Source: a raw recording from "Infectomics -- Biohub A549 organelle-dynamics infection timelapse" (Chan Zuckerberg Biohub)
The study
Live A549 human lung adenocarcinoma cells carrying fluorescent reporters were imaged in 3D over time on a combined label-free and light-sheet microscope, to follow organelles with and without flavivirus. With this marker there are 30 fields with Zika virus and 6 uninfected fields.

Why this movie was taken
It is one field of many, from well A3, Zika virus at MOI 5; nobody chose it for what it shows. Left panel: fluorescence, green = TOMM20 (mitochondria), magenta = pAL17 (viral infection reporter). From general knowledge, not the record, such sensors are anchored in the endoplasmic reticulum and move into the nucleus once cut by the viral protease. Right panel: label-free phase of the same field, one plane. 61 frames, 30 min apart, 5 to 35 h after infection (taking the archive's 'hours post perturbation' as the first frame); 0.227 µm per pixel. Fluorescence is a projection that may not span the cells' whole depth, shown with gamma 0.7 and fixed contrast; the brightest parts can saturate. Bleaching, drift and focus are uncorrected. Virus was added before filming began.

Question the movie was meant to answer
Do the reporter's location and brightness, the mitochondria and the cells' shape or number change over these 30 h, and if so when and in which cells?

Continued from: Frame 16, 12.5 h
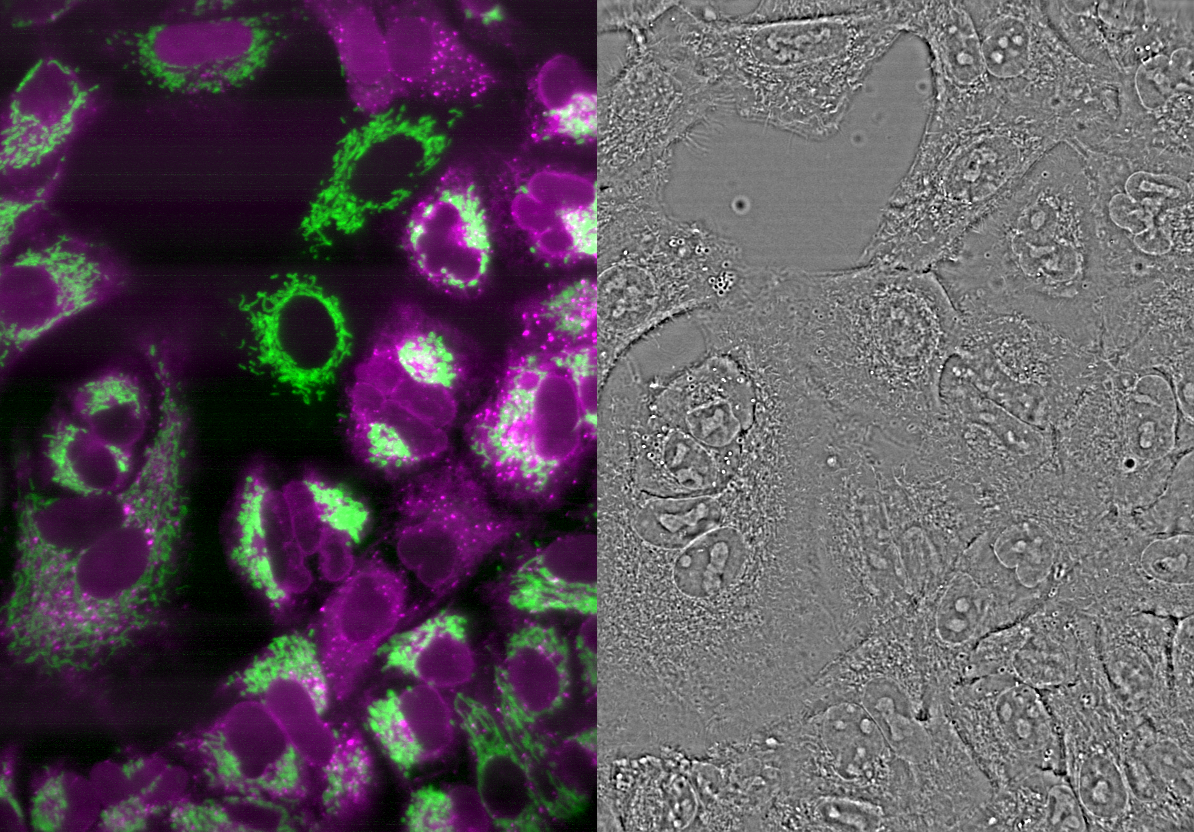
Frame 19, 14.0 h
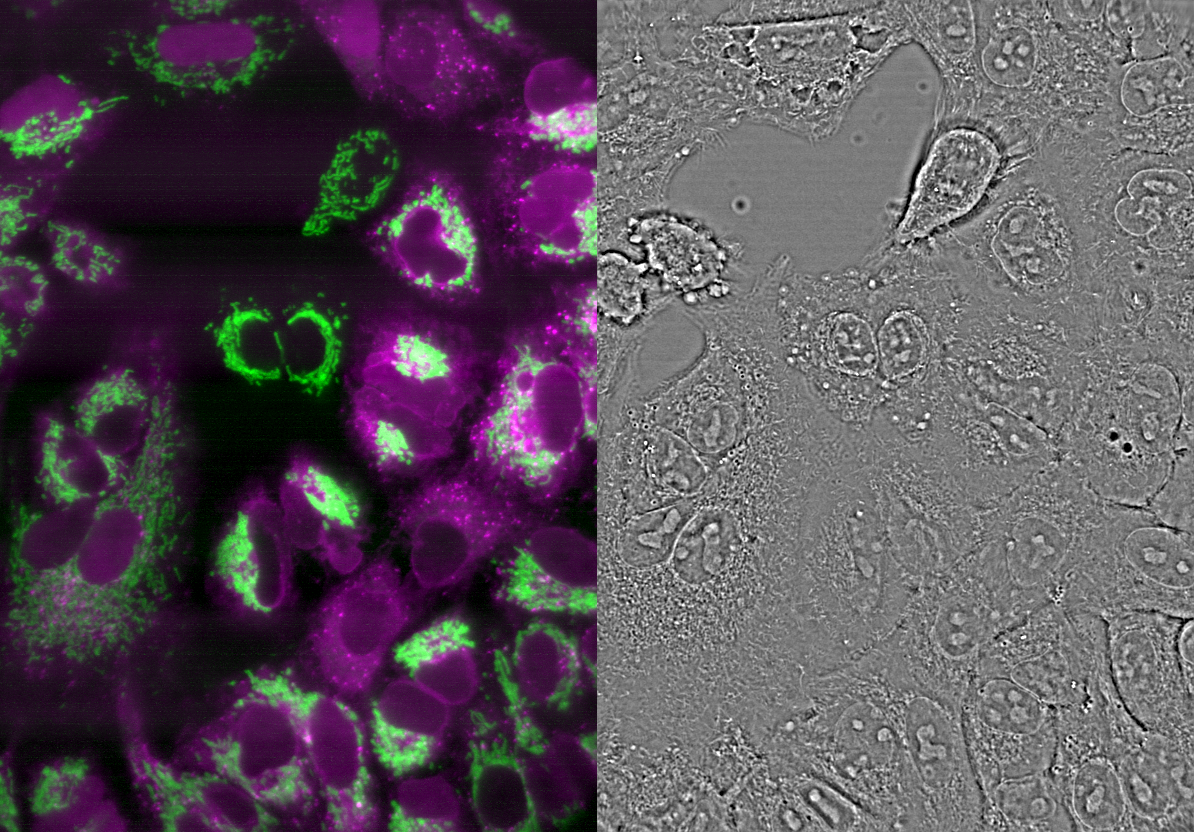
The pAL17-poor, bright-TOMM20 cell completes a rapid division, showing that at least this A549 cell is still cycling at 14 h. It rounds by 13 h with a plate-like structure, probably aligned chromosomes, and short mitochondrial pieces. By 13.5 h it is two daughters with beaded margins, which flatten by 14 h as their mitochondria form longer crescents. The edge beads are largely gone, so they fit membrane recovery after cytokinesis rather than death. The upper bright-TOMM20 cell has since contracted to a teardrop with retraction fibres and mitochondria over its former nuclear area, probably entering mitosis. A left-hand cell is now two small blebbing bodies, each with mitochondria; division is likely, but apoptosis is possible.

The reporter switch has spread beyond the top cell. By 13 h the upper-left cell that divided around 12 h has a brightly filled nucleus, with its mitochondria still threads packed to one side. The large two-nucleus cell follows: its nuclei were plainly dimmer than its cytoplasm at 12.5 h and are close to level by 14 h, and it has not divided. The top cell, at nearly three times its cytoplasm, has pulled its margin into a scalloped, high-contrast edge; retraction is not specific to virus. The pair with compact mitochondrial clusters and the older central daughters still keep dimmer nuclei.

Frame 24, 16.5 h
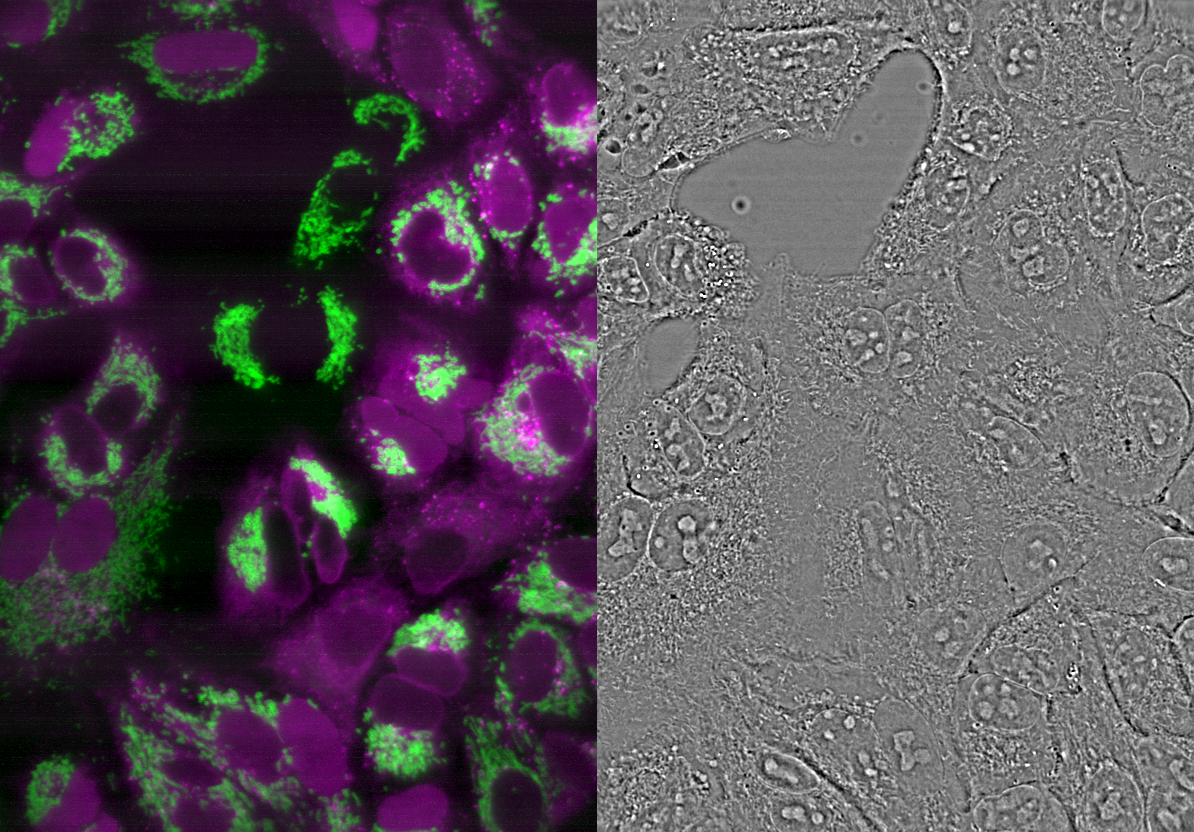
The protease-like switch now runs through several A549 cells. The large two-nucleus cell, flat and undivided, has both nuclei brighter than its cytoplasm from about 15 h. The upper-left nucleus stays filled, as does the top cell's, while the top cell respreads its scalloped margin by 16 h, so that retraction was reversible. The pair born around 9.5 h, still with compact mitochondrial clusters, is catching up: nuclear signal climbs steadily from about half the perinuclear level at 13–14 h to nearly level now. Two lower-left neighbours are also approaching parity. None of these changes coincides with rounding, so viral cleavage is more likely than mitotic carry-over.

The switch does not immediately stop division. In the strong-pAL17 cell with a lobed nucleus at the right edge, nuclear reporter rises from about 0.6 to 0.95 of its surroundings between 13 and 14.5 h; the cell then rounds by 15 h with fragmented mitochondria, divides by 15.5 h, and its respread daughters have filled nuclei.

Elsewhere the teardrop cell was in mitosis: by 14.5 h it is two flattening daughters, whose mitochondria settle on opposite outer flanks. The blebbing pair at the left respreads with intact nuclei, favouring division over apoptosis.

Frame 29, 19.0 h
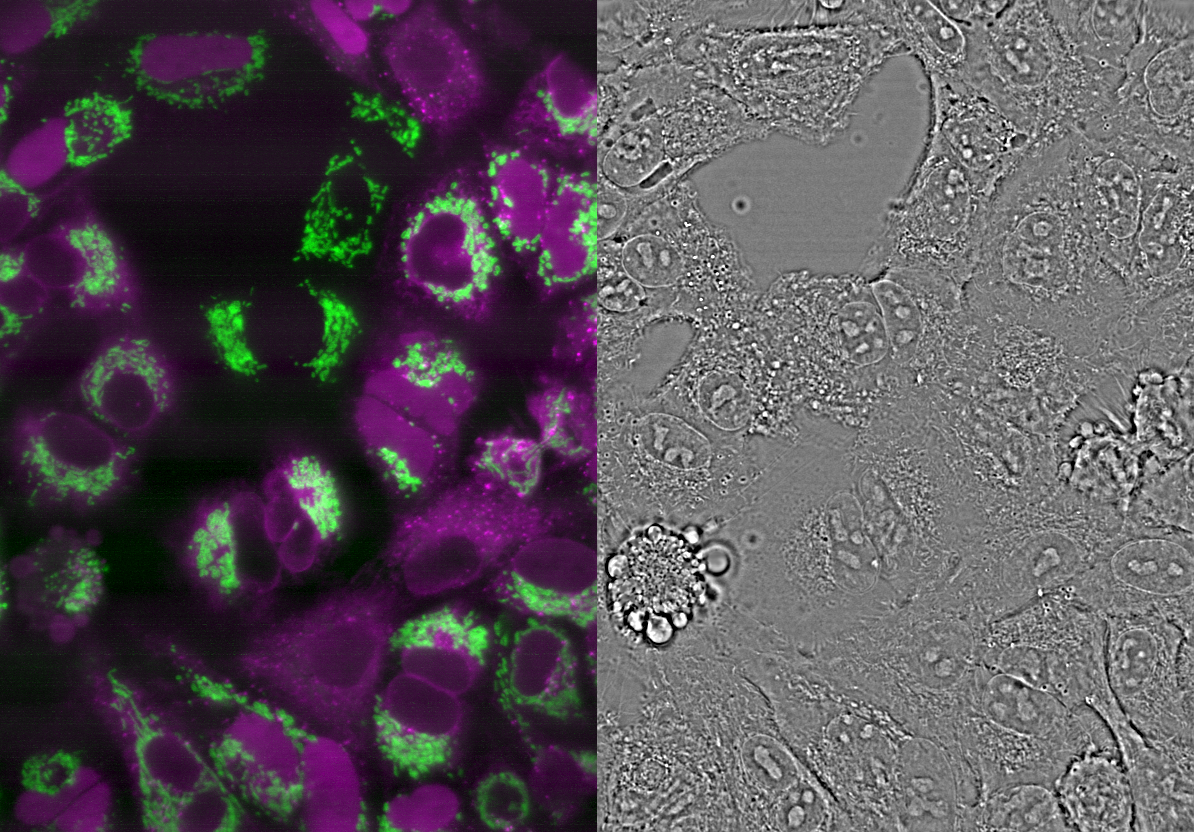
Cell loss now joins division, and the first clear casualty had switched. The large two-nucleus cell kept pAL17-filled nuclei from about 15 h and stayed flat with fine mitochondria until 18 h; within half an hour it detaches into a ball covered in blebs. By 19 h it is smaller with fewer, larger blebs, its mitochondria condensed and pAL17 dim and no longer outlining two nuclei. That fits apoptosis, with actomyosin-driven blebbing, better than the cleaner rounding seen in mitosis. Virus-triggered death is plausible, though other work finds Zika-induced apoptosis in A549 cells mostly later, around 48 h (PMC6912272).

The right-hand cell with the perinuclear pAL17 patch contracts by 18.5 h around a reporter-dim core, then becomes two blebbing lobes joined by a narrow neck threaded with mitochondria. Late cytokinesis with a blebbing cortex is likeliest, even though its mitochondria stayed thread-like; respreading would confirm it.

More nuclei are filled. In the pair born around 9.5 h they are now about 1.4 times their surroundings, while the mitochondrial clusters loosen, so that compaction was partly reversible. Two lower-left neighbours have filled too, and the right-edge daughters stay filled among rounder, beaded mitochondria. A lower-right cell is also rounding, fate unclear.

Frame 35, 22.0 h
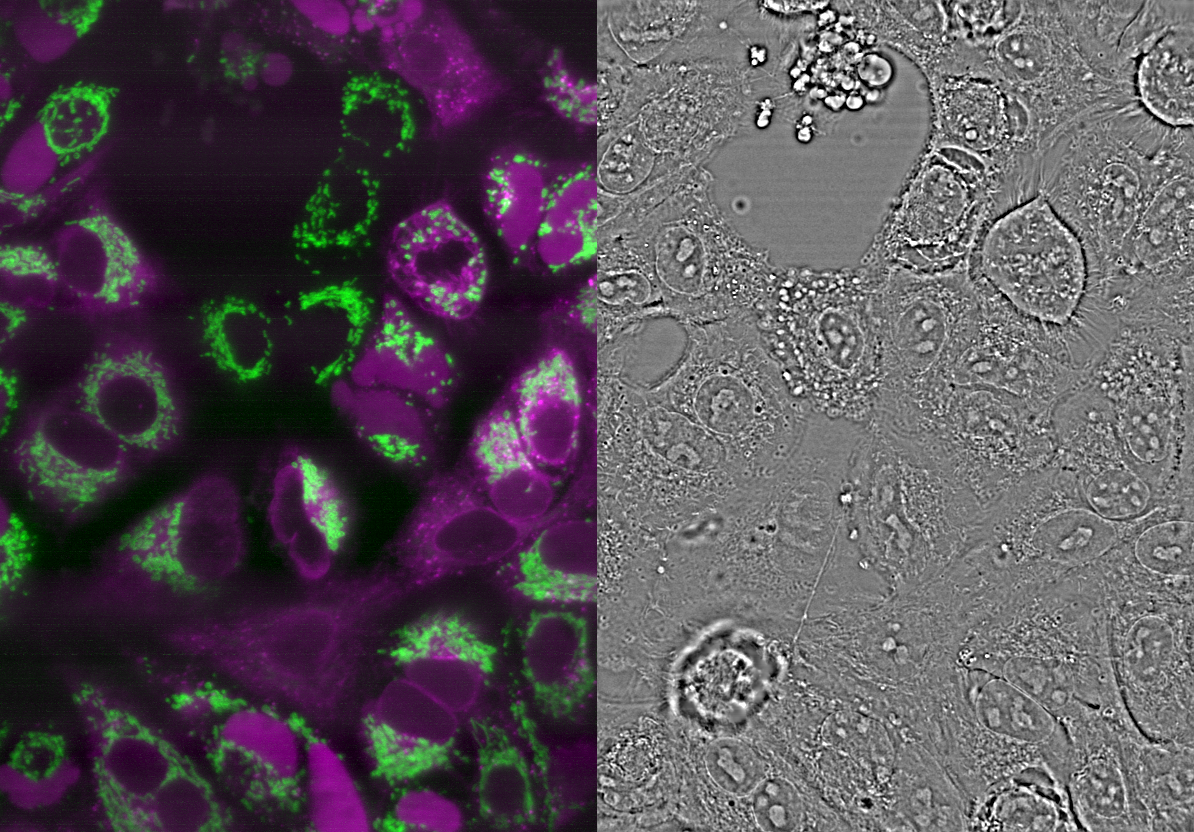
The top A549 cell, the first to switch, has died. It stays spread, with pAL17 filling its nucleus as it has since about 10 h, through 21 h, then by 21.5 h collapses into a cluster of blebs and loses most fluorescence. This looks apoptotic, and virus-triggered death following protease cleavage is plausible; the gap of about 11–12 h between filling and collapse is far longer than the roughly 4 h in the two-nucleus cell, so the switch does not set a fixed countdown.

The two-nucleus casualty shows a later stage: its blebs give way by 20 h to a smoother ball with little TOMM20 or pAL17, probably as its membranes fail.

The right-hand cell with the blebbing lobes was dividing: it respreads by 20 h as two daughters with intact nuclei. The cell above rounds only at 22 h, with retraction fibres and dispersed mitochondrial pieces around a reporter-poor core, probably mitosis; its nucleus had kept a reporter rim until then.

The left bright-TOMM20 daughter accumulates large, high-contrast granules, perhaps droplets or vacuoles, while its mitochondria extend from a crescent into a ring; lacking pAL17, its infection status remains unknown.

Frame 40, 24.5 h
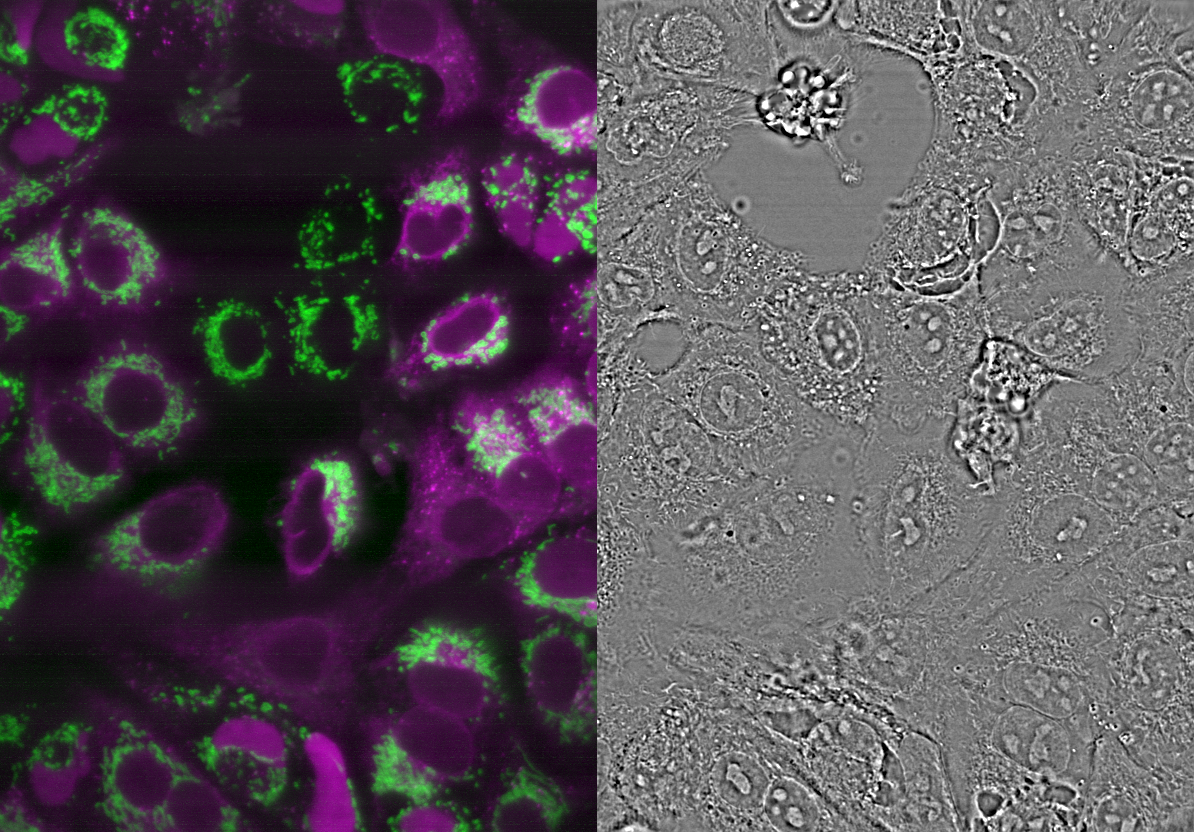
Death now takes two adjoining cells almost together, and both had switched. These neighbours of the bright-TOMM20 cells, the pair born around 9.5 h, had pAL17 filling their nuclei since about 17 h and beaded mitochondria on opposite flanks at 22 h. Their outlines turn angular and granular by 22.5 h, and by 23 h both are clusters of blebs that then lose nearly all fluorescence. As in the top cell, apoptosis after viral protease activity is plausible, though the cause of death remains unproven.

The cell that rounded at 22 h was indeed in mitosis: by 22.5 h it has two daughters, and by 23 h they show pAL17 rims around dimmer nuclei as their short mitochondria gather into rings, then caps. Their mother had also kept a rim, so this shows that uncleaved reporter stays out of the nucleus when the envelope re-forms, and mitotic carry-over poorly explains the persistently filled nuclei elsewhere.

The upper-right filled pair survives, its mitochondria now scattered blobs over the nuclei. The earlier two-nucleus casualty is gone by 23.5 h, probably detached. Granules in the left bright-TOMM20 daughter have become less prominent, arguing against progressive vacuolation.

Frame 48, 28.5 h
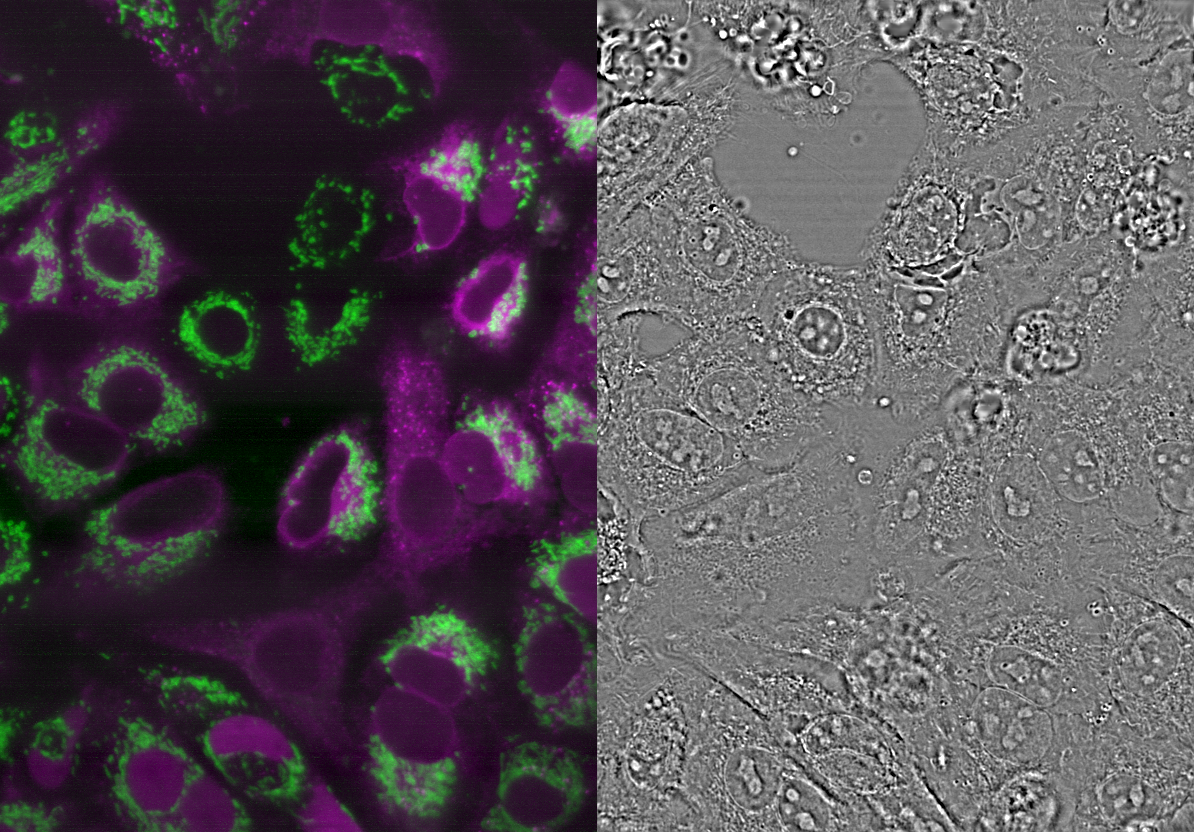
Death is now reaching more of the cells that had pAL17-filled nuclei, strengthening the link between the switch and collapse. The right-hand member of the upper-right filled pair had mitochondria in round blobs at 25 h; by 25.5 h it is a cluster of blebs, and it then loses nearly all fluorescence. Its sister stays filled, with scattered mitochondria, so a shared birth does not fix the time of death. At the upper left, a cell whose filled nucleus curved around a dense ball of mitochondria collapses by 26.5 h; the long-filled cell beneath it is still intact at 28 h but lost from view by 28.5 h. Apoptosis after viral protease activity remains the best guess, since no death marker is present.

A lower-left cell with two adjoining nuclei switches now: nuclear signal reaches that of its surroundings at about 25.5–26 h and is twice as bright by 28.5 h, while its mitochondria remain thread-like, so cleavage here precedes any fragmentation.

The 22 h daughters keep rim-like pAL17, although the upper one's nucleus becomes notched beside clustered mitochondria. Indentation therefore need not accompany reporter release. The left bright-TOMM20 daughter gathers its mitochondria into a tight ring around a rounder, sharply outlined nucleus while its sister keeps an open crescent; lacking reporter, neither reveals why.

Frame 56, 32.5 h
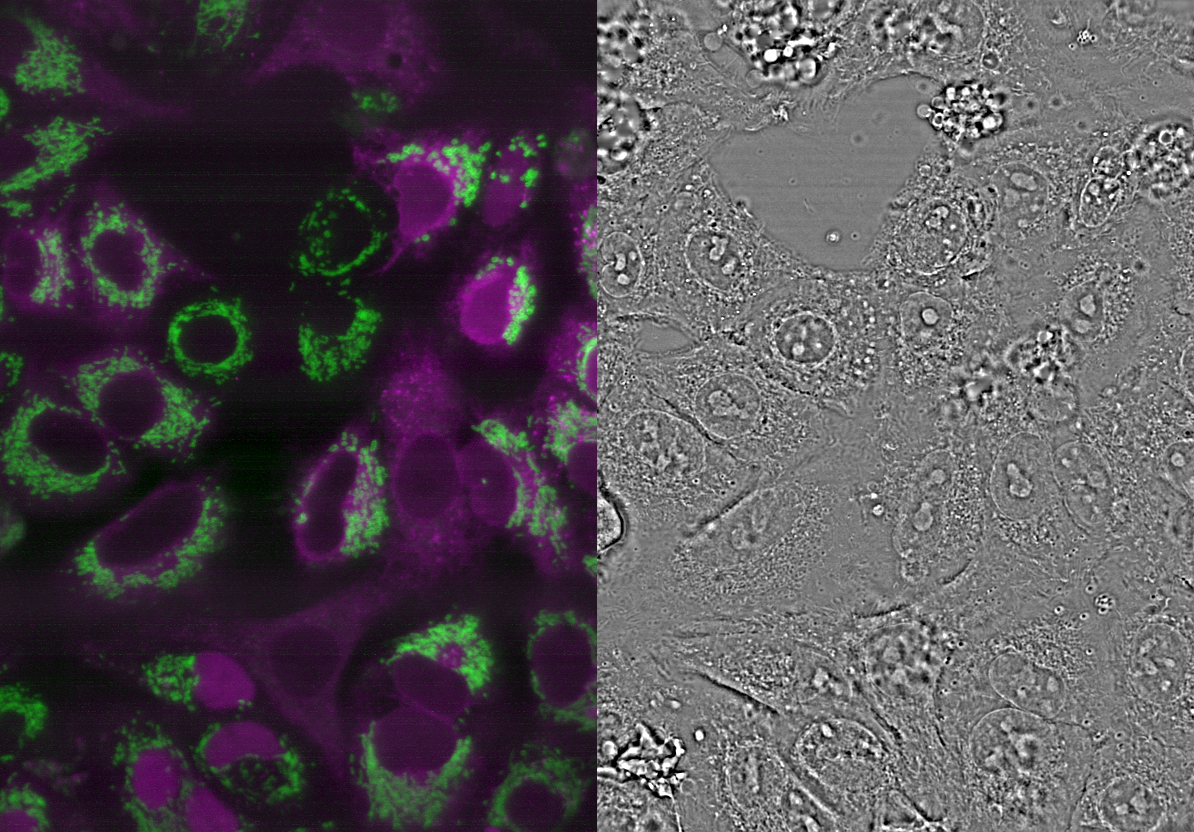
A protease-like switch occurs in the lower of the two cells I followed as the 22 h daughters. Its pAL17 stays mainly on the nuclear rim through 30.5 h, then the interior brightens from about 31 h and slightly exceeds the perinuclear signal at 32.5 h. Its nuclear envelope had re-formed hours earlier and it does not round, so mitotic carry-over is unlikely; viral cleavage fits best. Its mitochondria are packed along one side, but they were already short, rounded grains several hours before the nucleus filled, so this cell does not show the switch preceding fragmentation. Its sister's nucleus is also more evenly filled, whereas the central lobed cell keeps its reporter rim throughout. The lower-left cell with two nuclei continues to fill, still with thread-like mitochondria.

Death continues. A lower-left cell with a pAL17-filled, crescent-shaped nucleus around compact mitochondria, filled for many hours, becomes a cluster of blebs by 30.5 h, then crumples. The top TOMM20-positive, pAL17-poor cell collapses between 31 and 32 h and loses most TOMM20, probably by apoptosis. Without reporter, its infection cannot be read, so death is not limited to cells with a visible switch.

